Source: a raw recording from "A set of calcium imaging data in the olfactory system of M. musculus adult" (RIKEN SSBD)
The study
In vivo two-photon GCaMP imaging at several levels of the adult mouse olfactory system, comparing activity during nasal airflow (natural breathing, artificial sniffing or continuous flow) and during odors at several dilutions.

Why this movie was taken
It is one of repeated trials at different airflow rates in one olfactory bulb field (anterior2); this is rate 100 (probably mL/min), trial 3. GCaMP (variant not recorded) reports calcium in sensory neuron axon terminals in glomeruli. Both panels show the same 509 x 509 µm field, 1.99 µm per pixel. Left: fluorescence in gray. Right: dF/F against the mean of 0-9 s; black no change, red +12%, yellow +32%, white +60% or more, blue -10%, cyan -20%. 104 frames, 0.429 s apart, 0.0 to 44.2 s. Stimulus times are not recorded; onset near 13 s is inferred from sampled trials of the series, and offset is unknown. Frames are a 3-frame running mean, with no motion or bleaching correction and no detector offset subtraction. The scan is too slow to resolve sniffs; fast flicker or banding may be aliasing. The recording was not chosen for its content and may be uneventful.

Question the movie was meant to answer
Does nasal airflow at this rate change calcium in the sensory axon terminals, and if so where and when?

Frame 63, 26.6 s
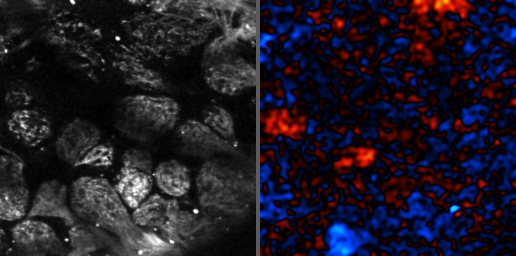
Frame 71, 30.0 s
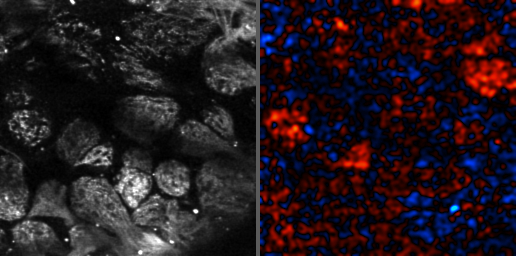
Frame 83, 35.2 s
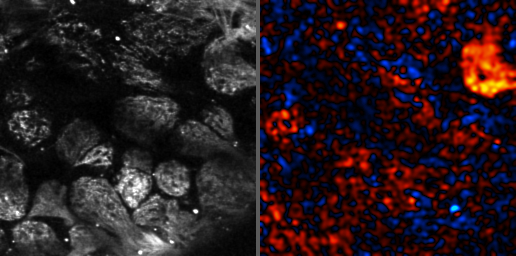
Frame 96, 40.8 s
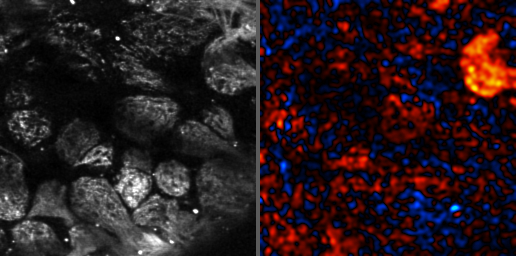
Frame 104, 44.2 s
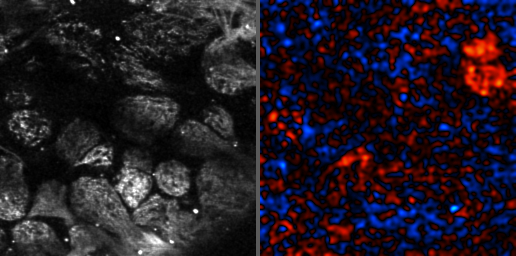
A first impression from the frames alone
One receptor territory is excited only after the airflow responders switch off. Seen: this territory is at or slightly below baseline while the punctate glomerulus, upper-edge patch and fibre foci are active. It crosses baseline near 27 s, fills its outline, peaks near 36 s (+23% in the lower lobe by the notes) and is still raised at 44.2 s. The rise lasts far longer than one breath or GCaMP decay and stops at a sharp border. According to the notes, it recurs in two of five other trials of this field. Inference: a variable off-response, rebound spiking, delayed arrival of trace odor, or a chance odor or breath event. A sensory axon off-response lasting over 15 s would be unusual, because terminal calcium normally follows the stimulus.

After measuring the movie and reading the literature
A nose-input cluster sometimes brightens after airflow stops
In one mouse, a cluster of smell-nerve endings that did not respond to airflow through the nose brightened slowly above its starting level around the time the airflow seemed to stop, in three of six recordings, all made at the gentler airflows.

The tests that would settle the cause cannot be run here: there are no valve or breathing records, no variation in flow duration, no filtered-air control, and the remaining trial (50_4) was refused. What follows is an observation in one field of one mouse.

Airflow excites several sensory axon territories from about 14 s until about 24-26 s. One two-lobed territory at the right edge stays slightly below baseline meanwhile (-2.3%), then climbs from about 25-26 s to +33% near 38 s and is still +19% at the end. The signal stops at the anatomical border, both lobes rise together, control glomeruli change by at most +2.4%, and texture is preserved. The movie's running mean covers about 1.3 s, too short to make a ramp of about ten seconds, and excerpting cannot create it because every frame was used. 'Only after the responders switch off' is too strong: other responders are falling but still 9-15% up when the rise begins.

The territory rises above its pre-flow baseline in 3 of 6 movies (50_1 +0.59, 100_2 +0.28, 100_3 +0.26) and from the level just before offset in 4 of 6. The fourth, 100_1, starts raised, decays, and only returns to baseline. 200_1 cannot be told from control glomeruli and 300_4 shows nothing. The four starts span 25.4-28.6 s and no comparable rise precedes offset in any of the six, which makes pure chance less likely without excluding it. Rise size falls with airflow rate (Spearman -0.94 or -0.82 depending on reference, exact P 0.008 or 0.033), but this was noticed afterwards, with single trials at three of the four rates.

The mechanism is untested. Simple rebound fits poorly because the deepest dips precede no overshoot. A ligand diluted by flow that builds up or is released afterwards fits one territory, slow kinetics and weaker responses after strong flow (about 40%), yet does not explain the overshoot by itself. A long latency from flow onset, or resumed breathing, fits equally well in time.

The probable source (Iwata et al. 2017) was unreadable, so it may contain this. The nearest paper opened, PMC6768483, shows ventral-lateral glomeruli quiet during clean air and activated when vacuum returns. What is left as new is a slow, long-lasting rise in one territory after the apparent end of flow, larger after weaker flow. Opening 50_4 gives a clear prediction: a large rise from about 25-29 s.

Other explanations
1. Post-inhibitory rebound or mechanosensory OFF signal (~15%). For: T dips in all six trials; a second glomerulus (x80, y240), suppressed 16-52% during flow, ends above baseline by +13% at 50, +3 to +5% at 100, +3% at 200 and 0% at 300. Against: deeper dips (-9%; 300_4, 100_1) precede no overshoot, and dips of 1-2% precede the three overshoots.
2. Another scheduled event, a long latency from flow onset, or return of breathing or pressure change (~25%). For: apparent flow duration is about the same in every movie. Not testable here.
3. Chance odor encounter, spontaneous or brain-state event (~15%). For: only 3 of 6 overshoot; amplitude at one rate runs from -0.003 to +0.28; 100_1 starts with T raised and decaying, so T can be active outside the post-flow period (or this is the tail of a preceding trial). Against: four starts within 3.2 s, and no pre-offset difference above 0.028 in six movies.
4. Motion, focus, display or haemodynamics (~5%). For: single channel, uncorrected movies. Against: border, texture and flat neighbours.

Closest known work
NEAREST, PMC6768483 (opened): OSN calcium in mouse. 50.6% of 149 lateral-bulb glomeruli responded more to odor removal (vacuum onset) than to odor onset at 0.1% odor; with clean air, a ventral-lateral glomerulus lost most breathing responses during air delivery and was strongly activated when vacuum returned, depending on flow rates and pressure change. Same: sensory input excited at the end of an air period, only in some glomeruli. Differs: vacuum onset rather than apparent flow end, lateral bulb (absent dorsally). Left as new: a slow ramp (5-11 s fitted) lasting >15 s, in one territory, larger after weaker flow.
PMC13116878 (opened): basal glomerular activity depends on nasal airflow, with a small ambient-odor part. Same: glomerulus-specific airflow dependence. Differs: no flow-end transient in the passages read.
PMC7335155 (opened): antagonism and inhibitory responses in OSN terminals. Differs: odors; no post-offset rise in the passages read.
PMC8270923 (opened): Xenopus; passages read do not address this.
PMC5960692 (abstract only): odor-specific post-stimulus calcium in Drosophila ORN axons. Differs: species, odor.
PMC3578271 (abstract only): juxtaglomerular neurons code odor offset. Differs: not sensory axons.

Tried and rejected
MEASUREMENTS AGAINST THE READING
- No rise over baseline in 3 of 6 trials (100_1, 200_1, 300_4).
- 200_1 rise (+0.046) is below a control glomerulus (0.067) and the left-edge region (0.071). A faint T outline shows in its map, but I do not count it.
- The left-edge region also rises after offset (+0.02 to +0.08), so small recoveries are not unique to T.
- Responders are still 9-15% up when T starts in the main movie.
- Many pixels outside T are also raised >12% late in 50_1 (1,752 of 4,057) and 300_4 (1,042, none in T).
- Rate ordering weakens with a pre-flow reference (P 0.033).
- 300_4 and 200_1 values depend on the normaliser: 300_4 is +0.033, +0.015, +0.006 or -0.022.
CORRECTED FROM MY FIRST DRAFT
- 'Fitted starts within 1.0 s' used only the three largest trials; all four span 3.2 s.
- 'Every 50/100 trial' now separates overshoot (3 of 4) from recovery (100_1).
REJECTED
- Motion or focus and temporal averaging.
- Rebound proportional to suppression, as a simple account.

